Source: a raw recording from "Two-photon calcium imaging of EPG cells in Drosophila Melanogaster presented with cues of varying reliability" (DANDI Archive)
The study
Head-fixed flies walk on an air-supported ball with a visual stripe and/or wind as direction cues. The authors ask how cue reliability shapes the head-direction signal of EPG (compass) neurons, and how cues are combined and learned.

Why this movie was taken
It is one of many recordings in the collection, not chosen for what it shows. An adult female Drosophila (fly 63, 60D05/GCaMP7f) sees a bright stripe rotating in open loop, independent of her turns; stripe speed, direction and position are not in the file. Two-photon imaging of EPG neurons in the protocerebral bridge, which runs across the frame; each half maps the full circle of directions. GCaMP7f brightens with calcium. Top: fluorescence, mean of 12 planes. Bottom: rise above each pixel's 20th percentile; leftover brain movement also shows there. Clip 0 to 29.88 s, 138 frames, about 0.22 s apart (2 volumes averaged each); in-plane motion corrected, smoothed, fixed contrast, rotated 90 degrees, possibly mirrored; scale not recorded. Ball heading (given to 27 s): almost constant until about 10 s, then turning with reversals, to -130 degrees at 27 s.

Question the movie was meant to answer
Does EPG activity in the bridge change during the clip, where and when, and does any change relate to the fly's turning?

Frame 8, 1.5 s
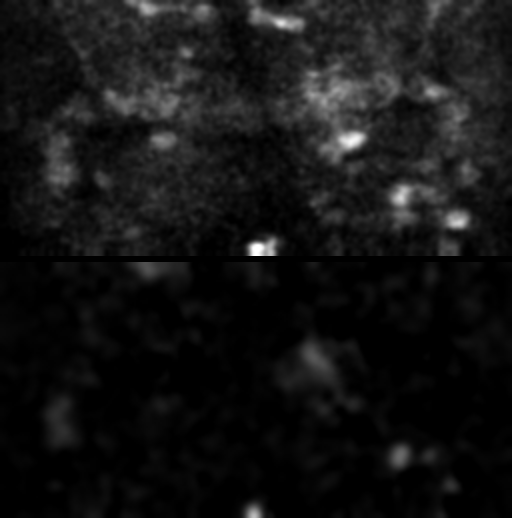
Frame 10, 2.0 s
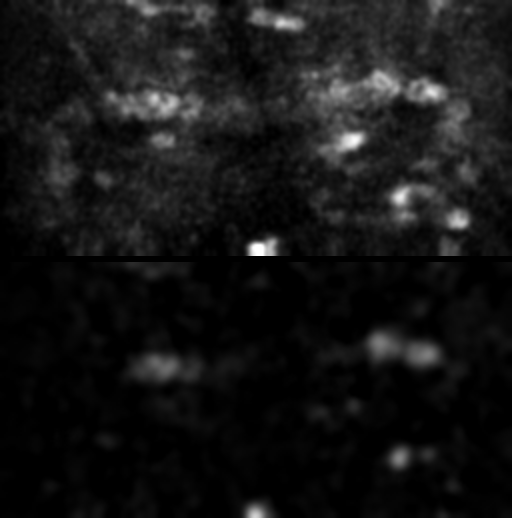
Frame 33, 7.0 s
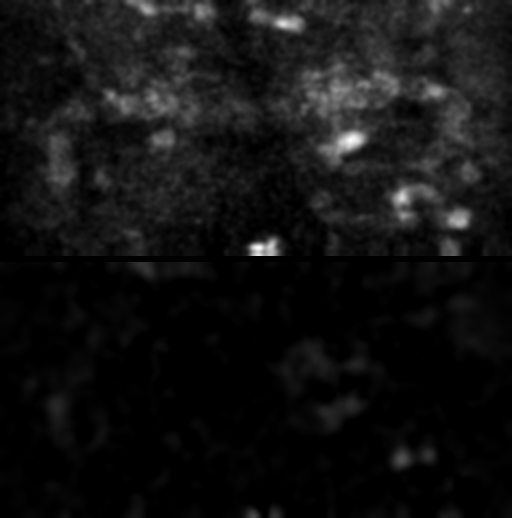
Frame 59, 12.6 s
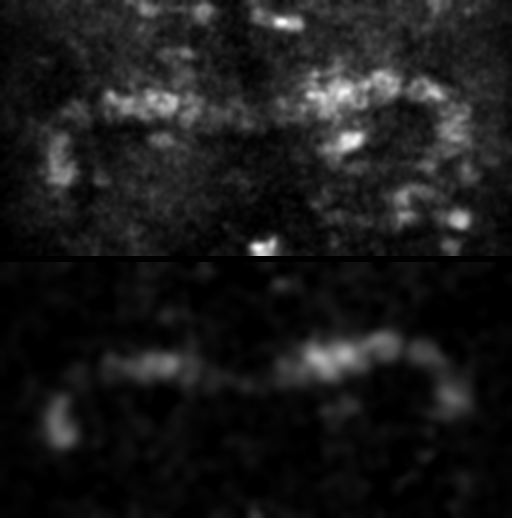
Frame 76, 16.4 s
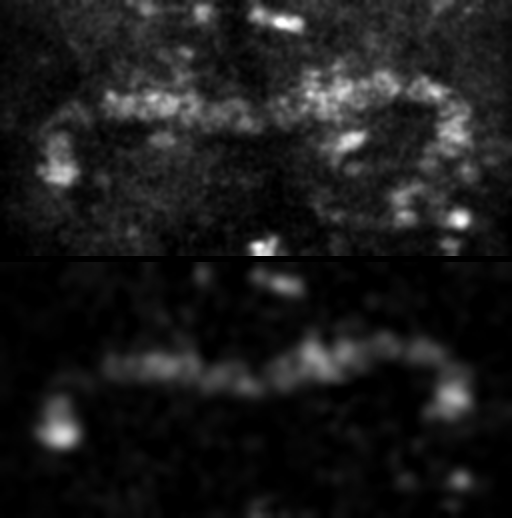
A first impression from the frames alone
EPG peak strength jumps within about one cycle as turning begins, while the 1.9 s circuit keeps its rhythm. Seen: six weak left-middle pulses are followed, with no skipped or extra beat, by ten much stronger ones. The kymograph shows a step rather than a ramp, and pulse spacing stays near 1.9 s on both sides. Heading is unchanged at 10 s, shifted 6 degrees by 11 s and 34 by 12 s. Established: EPG peak size can grow with rotational speed. Inference: one input, probably the open-loop stripe through ring neurons, sets position, and a separate locomotor or arousal signal sets gain. The notes report a similar step in a second recording of this fly. Order of turning and gain is unresolved.

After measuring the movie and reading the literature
One fly's compass brightens as turning starts
In two of two recordings of one fly, compass neurons weakly followed a fast rhythm, probably a stripe circling her, while she was not turning, and the same signal became about three times stronger within about a second of her starting to turn, with no missed beat.

What cannot be tested comes first: the file has no stripe position, forward walking, static marker or separate planes, and no neuron was manipulated. What raised the signal is therefore inference.

EPG neurons carry the fly's sense of direction as a bump of activity, copied in each half of the protocerebral bridge. For ten seconds this fly barely turned, and the bridge showed a faint alternating pattern. Near 11 s she started turning, and within about a second the same pattern became three to four times stronger on both sides. The first reader's observation is confirmed: amplitude rose in 4 of 4 regions, the period stayed near 1.9 s, and this was much the largest step in the clip. The spatial pattern was much the same (correlation 0.92).

The same fly's second clip is the best replicate. She was still until about 19 s, and the step came at 19.2-19.4 s. So the threefold step is 2 of 2 clips, one fly. It is 0 of 4 in other flies. Three stripe flies show only 1.22-1.35 times more in moving seconds, not significant by rank test for fly 30, and in fly 66 strength falls early although she turns. The wind fly's mean rises at turning onset.

Could the display produce it? Fixed contrast and baseline subtraction cannot, since I measured raw-scaled fluorescence and the clip is the whole file. Averaging 12 planes hides axial movement, so a small focus contribution is possible: background rose 8-14%. An unchanged bright cell beside the bridge argues against it as main cause. Averaging two volumes, GCaMP and 1-s heading samples leave the order of turning and gain open.

The interpretation is partly supported. Fitted speeds near 189 and 93 deg/s sit 3-5% above the protocol's 180 and 90, so the stripe probably sets position; phase did not follow 130-170 degrees of turning. A movement or arousal signal probably sets gain. Against strict separation, lag grew about 15-18 degrees, under half a frame, and tuning broadened by one phase bin. Against turning alone, both clips start brighter without turning.

Most of this is known. Fisher et al. report that bump amplitude rises with rotational speed, open-loop periods included, and depends on ExR2 dopamine neurons; Turner-Evans et al. agree on amplitude but saw no width change. I did not find it in the source passages read; Extended Data Fig. 7 could not be seen. What is left is one clear rest-to-turn example with the rhythm intact.

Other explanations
1. Focus change or brain movement at movement onset. For: background up 8-14%, one spot up 1.11-1.20 times; planes are averaged, so axial movement cannot be tested directly. Against: bright non-bridge cell unchanged (0.99, 0.97), mean and modulation rise by different factors (about 1.6 and 3-4), the new brightness travels along the bridge. As main cause about 5%.

2. Stripe became brighter or changed speed. No stripe log. Against: unchanged period, and steps at 11 s and 19 s, each with turning; the protocol describes one speed per block. About 3%.

3. Gain graded with turning speed rather than switched. For: published correlations. Against: no relation within moving seconds in 5 of 5 clips (rho 0.00, 0.17, -0.18, 0.31, -0.07; all p above 0.15), but with few 1-s bins this is weak. About 45%.

4. Arousal that drives both walking and EPG activity. Not separable here; about 40% (overlaps with 3).

5. Self-motion (PEN) drive rather than a modulator. Not testable here; Turner-Evans' model makes bump amplitude sensitive to velocity input.

6. Activity comes before the turn. Order unresolved: heading is sampled at 1 s, frames are 0.22 s, GCaMP is slow, and the timebase may be 3-5% off, which is 0.3-1 s at these times.

7. Internally generated rhythm. About 3%, as fitted speeds cluster near protocol speeds.

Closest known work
PMC9729112 (Fisher et al. 2022; passages read) is nearest. EPG bump amplitude correlates with rotational speed (Fig. 4d,e; training plus open-loop test period, stripe about 18 deg/s), which it says confirms Seelig & Jayaraman 2015, Green 2017, Turner-Evans 2017 and Dana 2019. Hyperpolarizing ExR2 dopamine neurons almost removes the correlation; activating them transiently raises amplitude. Same: stronger EPG bump when turning, including with an open-loop stripe. Left as new: a single rest-to-turn transition in one fly, with a stripe about ten times faster and cue rhythm intact.

PMC5440168 (Turner-Evans et al. 2017; passages read): E-PG bump amplitude, but not half-width, varies with angular velocity. Same for amplitude; the small broadening seen here differs but is one phase bin.

PMC12724720 (octopamine preprint; passages read): octopamine and dopamine sensor bump amplitude against rotational speed. Different signal.

Seelig & Jayaraman 2015 (PMC4704792): not in the open collection. Green 2017, Dana 2019: not read.

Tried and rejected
Rejected as cause: duplicate frames, saturation, in-plane drift, global brightness. Not seen: a change of rhythm or large phase reset; a slow ramp (halves control 0.92-1.13); the bump being pulled by the fly's own turning. Not found but weak: graded speed dependence within moving seconds. Not run, because data or calls were lacking: per-plane focus test, forward speed, stripe alignment, many onsets and offsets, lag test in other flies. Searches found no abstract describing a single-transition gain step with cue phase preserved; the search limit was reached and the id tried for Green 2017 was wrong.

